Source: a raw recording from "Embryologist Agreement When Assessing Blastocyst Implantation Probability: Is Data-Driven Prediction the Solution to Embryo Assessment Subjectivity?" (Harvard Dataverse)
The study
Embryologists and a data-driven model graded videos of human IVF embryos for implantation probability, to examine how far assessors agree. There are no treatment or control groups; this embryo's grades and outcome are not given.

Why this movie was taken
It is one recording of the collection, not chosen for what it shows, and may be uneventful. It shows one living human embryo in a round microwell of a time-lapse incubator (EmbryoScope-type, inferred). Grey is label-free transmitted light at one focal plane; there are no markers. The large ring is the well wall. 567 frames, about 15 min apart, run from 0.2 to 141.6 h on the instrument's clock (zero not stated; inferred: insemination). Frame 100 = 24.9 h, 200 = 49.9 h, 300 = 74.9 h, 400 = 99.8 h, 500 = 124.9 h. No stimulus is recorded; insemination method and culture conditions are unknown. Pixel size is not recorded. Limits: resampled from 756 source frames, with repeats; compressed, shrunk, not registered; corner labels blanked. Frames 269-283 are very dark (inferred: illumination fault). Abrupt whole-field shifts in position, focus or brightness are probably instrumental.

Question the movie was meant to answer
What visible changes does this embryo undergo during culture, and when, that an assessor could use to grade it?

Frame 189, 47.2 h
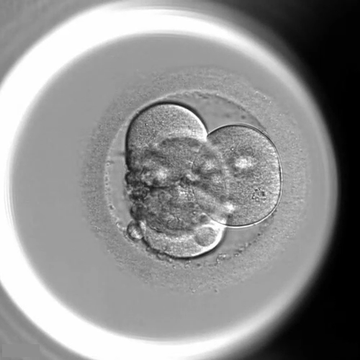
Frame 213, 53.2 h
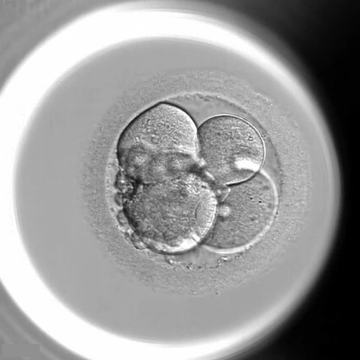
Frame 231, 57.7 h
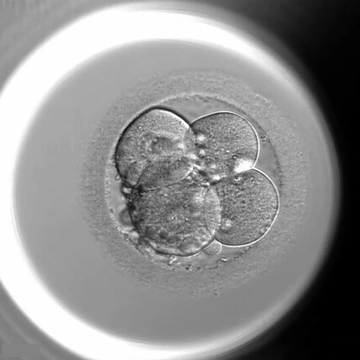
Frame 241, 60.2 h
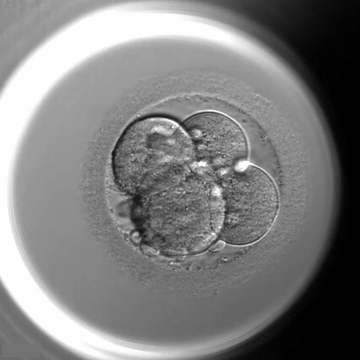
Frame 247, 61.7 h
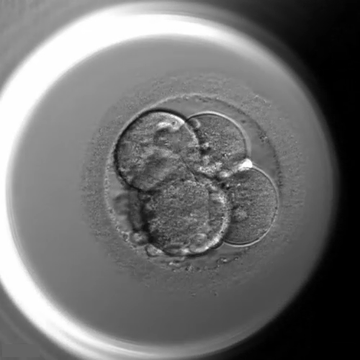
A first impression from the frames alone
Third-round division times cluster near multiples of the first cell-cycle length. Seen: the four cells arise within about 2 h (39 to 41 h) but divide at 52.6, 63, 64 and 75.4 h. The steps between these groups are about 11 and 12 h, close to the 11 to 13 h two-cell stage, so the third-cycle durations are roughly one, two and three cycle lengths. A simple delay would not predict even steps. Inference: slow cells may have skipped a mitosis or cytokinesis while an internal oscillator kept running, which would leave them binucleate or polyploid. Alternatively, a checkpoint may release them at gated times. With only four cells this could be chance.

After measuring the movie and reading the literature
Staggered third divisions, but no clock multiples shown
The four cells of this human embryo really do divide very unevenly, at about 53, 63, 64 and 75 hours, but their waits are not close to whole multiples of their own mothers' cycles, and uneven division in slow embryos is already known; why these cells wait was not tested.

The decisive tests, nuclear state through each wait and lineage-scored timing in many slow embryos, could not be run: there is one label-free plane and only one other staggered embryo was available. What can be judged is timing.

All four reported division times are right. Two cells divide at 38.8 and 40.7 h to make four, and these divide at 52.7, 63.0-63.2, 64.2 and 75.4-75.7 h, where a motion trace also peaks. The last cell's identity is inferred from its size, because it is hidden for hours.

If delayed cells waited whole numbers of cycles, their durations should be whole multiples of a cycle fixed in advance. The natural choice is each cell's own mother's cycle, 10.9 or 12.75 h. The three delayed cells waited 2.2-2.3, 1.75-1.84 and 2.74 of these, none near a whole number (p 0.35-0.66). Counting only the extra wait over the first cell does no better. Three cells would reveal a lattice with jitter of 0.1 cycle in 82% of cases but one of 0.2 in only 26%, so a loose lattice survives. In favour of the first reader, the gaps are even, and one period fitted afterwards gives p 0.02-0.07.

Of three other movies, two divide all cells within 1.5-3 h and cannot test the idea. ECGF_391 is staggered: two delayed cells near 2.0-2.1 mother cycles and one at 2.36. In all, 2 of 6 delayed cells lie near a whole number (p 0.12-0.34).

Evidence on skipped divisions is mixed. No abortive furrow was recognised in the waiting cells, but they overlap. The late cell shows several disc-like bodies that fade before it divides, with a disc visible afterwards. These may be nuclei, so multinucleation is possible; ploidy is unknown. Two divisions occur while the lamp is fading; that cannot paint a division, though an incubator disturbance cannot be ruled out.

Wide third-round asynchrony is known. The nearest paper gives per-blastomere third cycles averaging 14-24 h, with SDs up to 9 h and typical first and last lineages (PMC5081708). The 34.9 h wait is extreme against most of its classes. A series of 648 embryos gives a five-to-eight-cell interval of 22 +/- 19 h in discarded embryos (PMC4074839); here it is about 23 h. The record reports no such timing; the source paper could not be read.

I conclude ordinary in kind, if marked, asynchrony (about 75%), cause untested; the counting clock is a low-probability lead.

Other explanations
1. Skipped mitosis or cytokinesis while an oscillator runs (about 10%). For: even gaps; one clear disc in a lower cell at frames 174-198, but two or more disc-like bodies in the late cell at 289-297, fading by 300-302 and a disc visible again at 304-308, as nuclei would do around a mitosis, so multinucleation is possible. Against: no transient furrow or refusion recognised in 3 waiting cells near 52 h, a weak negative because of overlap; poor fit to whole mother cycles. The disc that fades at 200-206 is being covered by another cell, so breakdown cannot be claimed.
2. Release at gated times (about 5%). For: two cells divide about 1.2 h apart. Against: three time points cannot define a gate; no common event seen.
3. Wrong identity of the last cell (about 10%). For: hidden under others and in dark frames. Against: its size, and the cell count after 303.
4. Artefact. The division frames are real. The lamp fades from about frame 240 to 283 (brightness 156 to 16), so the 63 and 64 h divisions fall DURING the fade and the last follows its recovery by about 4.6 h. The fade cannot create a cell division in the image, but an associated disturbance of the incubator cannot be excluded.

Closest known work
Nearest: PMC5081708 (opened), Cleavage of Human Embryos, genealogy of 68 normal and 33 anomalous embryos. Same: per-blastomere third-cycle durations, unequal sisters, typical first and last lineages; class means 14-24 h, SD up to 9.3 h; third-round division period 10.0 +/- 4.6 h in EE embryos; extremely long cycles and absent cytokinesis listed as anomalies. Different: means and SDs only; no test of multiples in the parts read; 34.9 h exceeds most of its class means by 3 SD or more.
PMC4074839 (passages), 648 embryos: s3 10.2 +/- 8.7 h in transferred blastocysts, 21.8 +/- 19.1 h in discarded embryos; multinucleation in 25%. Different: no lineage.
PMC9356443 (passages): reverse cleavage (blastomere fusion, failed cytokinesis) is known. Different: none recognised here.
PMC10095474 and PMC12477988: not opened, search abstracts only.
Left as new: only the untested idea of spacing by multiples, which these data do not support.

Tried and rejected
Withdrawn on re-check: that discs in the daughter at 303-304 show vacuoles; the earlier discs fade by 300-302 and one is seen again at 304-308, which fits nuclei at least as well. Withdrawn: that the lamp fade coincides with no division. Withdrawn: that every duration lies within published spreads.
Rejected: embryo-wide fitted period (p 0.02-0.07) and the chance of a close central pair (0.6%), because range and windows were chosen after seeing the times. Offset form, extra wait in mother cycles: no support. Multiples of the first cell's own third cycle: 1.6-1.83 and 2.51, no better.
Inconclusive: counting attempted mitoses and nuclei. Fourth round: no division recognised from about frame 303 to 388, but small motion peaks at 343-345 stay unexplained and crowding prevents lineage scoring.

